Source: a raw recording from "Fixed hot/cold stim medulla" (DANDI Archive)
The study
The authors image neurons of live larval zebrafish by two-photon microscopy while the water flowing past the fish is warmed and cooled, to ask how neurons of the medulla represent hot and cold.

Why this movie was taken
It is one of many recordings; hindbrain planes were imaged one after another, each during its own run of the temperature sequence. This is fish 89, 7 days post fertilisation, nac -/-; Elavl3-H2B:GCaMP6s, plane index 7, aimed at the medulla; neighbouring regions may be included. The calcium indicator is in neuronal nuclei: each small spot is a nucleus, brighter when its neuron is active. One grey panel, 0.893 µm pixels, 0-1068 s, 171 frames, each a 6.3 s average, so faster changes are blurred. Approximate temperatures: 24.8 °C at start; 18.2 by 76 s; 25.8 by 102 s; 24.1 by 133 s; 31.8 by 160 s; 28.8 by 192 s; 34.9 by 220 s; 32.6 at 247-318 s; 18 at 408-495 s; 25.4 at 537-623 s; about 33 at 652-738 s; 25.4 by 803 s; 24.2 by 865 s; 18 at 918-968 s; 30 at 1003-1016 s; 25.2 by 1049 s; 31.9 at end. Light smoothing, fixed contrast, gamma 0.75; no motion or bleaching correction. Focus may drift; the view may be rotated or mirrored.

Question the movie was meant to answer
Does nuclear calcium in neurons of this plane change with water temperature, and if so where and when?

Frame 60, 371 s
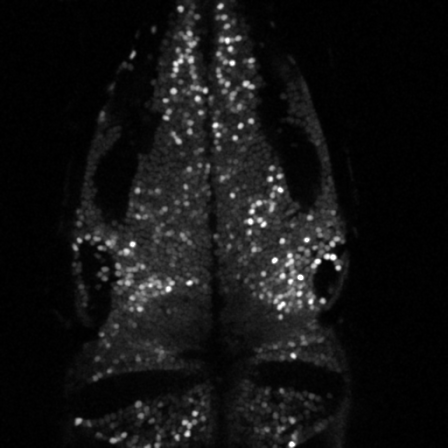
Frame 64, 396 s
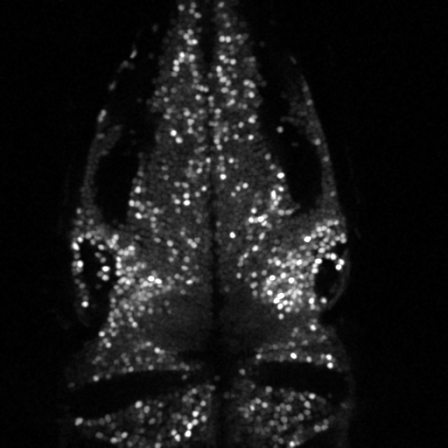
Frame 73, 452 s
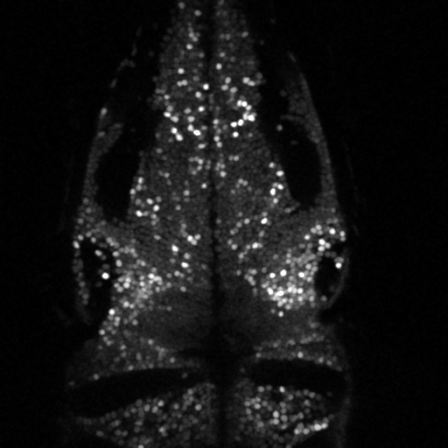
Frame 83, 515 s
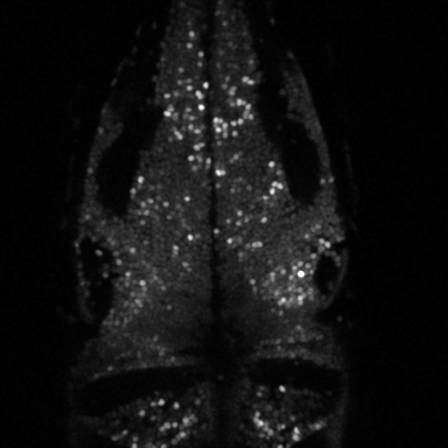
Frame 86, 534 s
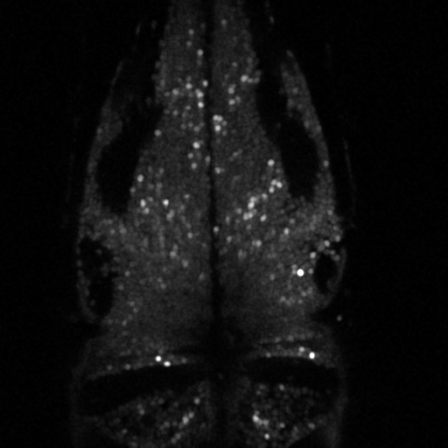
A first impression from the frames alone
Cold-driven rostrolateral neurons show hysteresis opposite to that expected from slow calcium clearance. Seen: both groups are strongly active at 371 s (about 24 °C, cooling), yet mostly dim at 515 s (about 21-22 °C, rewarming) and reduced at 980 s (about 20 °C, rewarming) compared with 905 s while cooling. Temperatures between listed points are interpolated. Known: slow nuclear GCaMP6s decay would leave rewarming frames too bright, not too dim. Inference: the neurons combine temperature level with direction of change, through sensory adaptation, rebound inhibition or input from warming-activated neurons. This matters because a pure cold-level code is ruled out if the water temperature is accurate at the fish.

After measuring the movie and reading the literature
Fish cold neurons adapt, so recent temperature matters
In three young zebrafish, most of the hindbrain neurons switched on by cold were brighter while water cooled than at the same temperature on the way back up after a long cold spell, a pattern that fits responses fading during the cold, as they do in mammalian cold-sensing nerve endings.

What is untested comes first. No recording here varies the length of the cold plateau alone, images the sensory afferents, or blocks inhibition. The loop is seen; its cause is inferred.

Two groups of nuclei beside the lateral dark spaces of the rostral hindbrain light up in cold water. In the long cold spell 102 of 122 cold-driven nuclei were brighter at 21.5 °C while the water cooled than while it rewarmed (mean dF/F0 3.88 against 1.12). Choosing nuclei without that spell (93 of 110) or subtracting local background (97 of 122) leaves this unchanged. The reader's own frames agree. The loop recurs in five of five other movies, three fish in all. It is not special to these groups: 76% of 233 other cold nuclei in the plane show it in the long spell.

The reader missed how the loop depends on history. In the first ramp, which turns round without a plateau, the raw loop is weak (68 of 122), reversed in three planes, and present in fish 62 (99 of 143). After plateaus it is strong, and the response itself fades at a constant 18 °C (5.57 to 2.91; 92 of 122 nuclei). Nuclei that fade more in one spell have larger loops in another (rho 0.52), though not in fish 62. Part of the contrast between turns is slow calcium: once a 6 s decay is deconvolved, the first turn has a loop as well (81 of 122).

No single temperature lag fits: after deconvolution turns one and two need 4-8 and 19-23 s in the main movie, and their ranges do not overlap in any of six movies. A few seconds of sensor lag may contribute. Averaging and the approximate temperature list could produce errors of that size, not the whole effect. A pure cold-level code with a constant lag is therefore ruled out, as the reader concluded.

Adapting output predicts held-out halves better than a rate term in six of six movies, but narrowly in the main one (0.946 against 0.924), and the set-point form of adaptation does worse than rate in two. Inhibition by warming adds nothing in three of three planes. I put adaptation as main cause at about 70%. The reader listed it among three mechanisms; the other two are neither needed nor excluded.

Adaptation with hysteresis is known in mouse cold nerve endings (PMC4591370), and mouse cool fibres adapt to background temperature (PMC7272120). No open paper from this dataset was found. What remains new is a counted central example in larval zebrafish, which may simply pass on the behaviour of the afferents.

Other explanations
1) Temperature lag. Fish lagging the sensor has the wrong sign. Sensor lagging the fish would need, after 6 s deconvolution, bootstrap ranges of 4-8, 19-23 and 11-16 s at the three turns in the main movie; ranges for turns 1 and 2 do not overlap in any of the six. It also does not explain fading at 18 °C. ~5% as main cause; a lag of some 5 s may contribute (11-14 s at the smallest in fish 62). 2) Direct coding of direction or rate plus level: lower cross-validation than output adaptation in 6 of 6 movies, by as little as 0.02-0.03 in the main one and fish 94. The deconvolved first-turn loop is in its favour. ~10% alone, more likely as a part. 3) Inhibition from warming-activated neurons: no gain over adaptation in 3 of 3 planes tested (0.945 to 0.946, 0.955 to 0.954, 0.941 to 0.930). Warm cells were not analysed. ~7%. 4) Rebound after inhibition at 32 °C: could raise the second cooling branch; does not explain plateau fading. ~5%. 5) Slow calcium clearance works against the loop and explains the even or reversed first turn in raw fluorescence. 6) Focus, drift, bleaching: response recovers in the third spell and repeats in other planes. ~3% with saturation and averaging.

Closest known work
Nearest: PMC4591370 (opened, passages), a model of mouse corneal cold nerve endings compared with recordings: firing rises on cooling, adapts, falls silent on rewarming; hysteresis in the response to a cold pulse is examined and tied to slow TRPM8 desensitisation. Same: loop direction, adaptation, static plus dynamic parts. Different: peripheral, mouse, spikes. PMC7272120 (opened, passages): mouse cool C-fibres with ongoing activity fire similarly at 32 and 22 °C baselines and are suppressed by warming; peripheral. PMC13171105 (opened, passages): cold-selective spinal projection neurons in mouse; the passages only mention adaptation of Trpm8 afferents in Methods. PMC10624821 (not opened, abstract): ON transients in fly thermosensory neurons. Left as new: a count of the effect in central zebrafish nuclei.

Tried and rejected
One fixed time shift; rate term as sole mechanism; warming inhibition; region specificity. A 'non-responsive' set (|correlation| <0.15) also fell, 1.12 to 0.59; such nuclei are not silent, so it is no clean control; ring subtraction was used instead and the loop remained. My first version gave the adaptation time as 33-80 s (an offset of 5 s omitted; it is 38-85 s), said that set-point adaptation beats rate in all movies (true only of in-sample fit), and used same-spell data for the fade-loop correlation; all three are corrected here. Frames 87-89 (movement burst) were left out of fits.

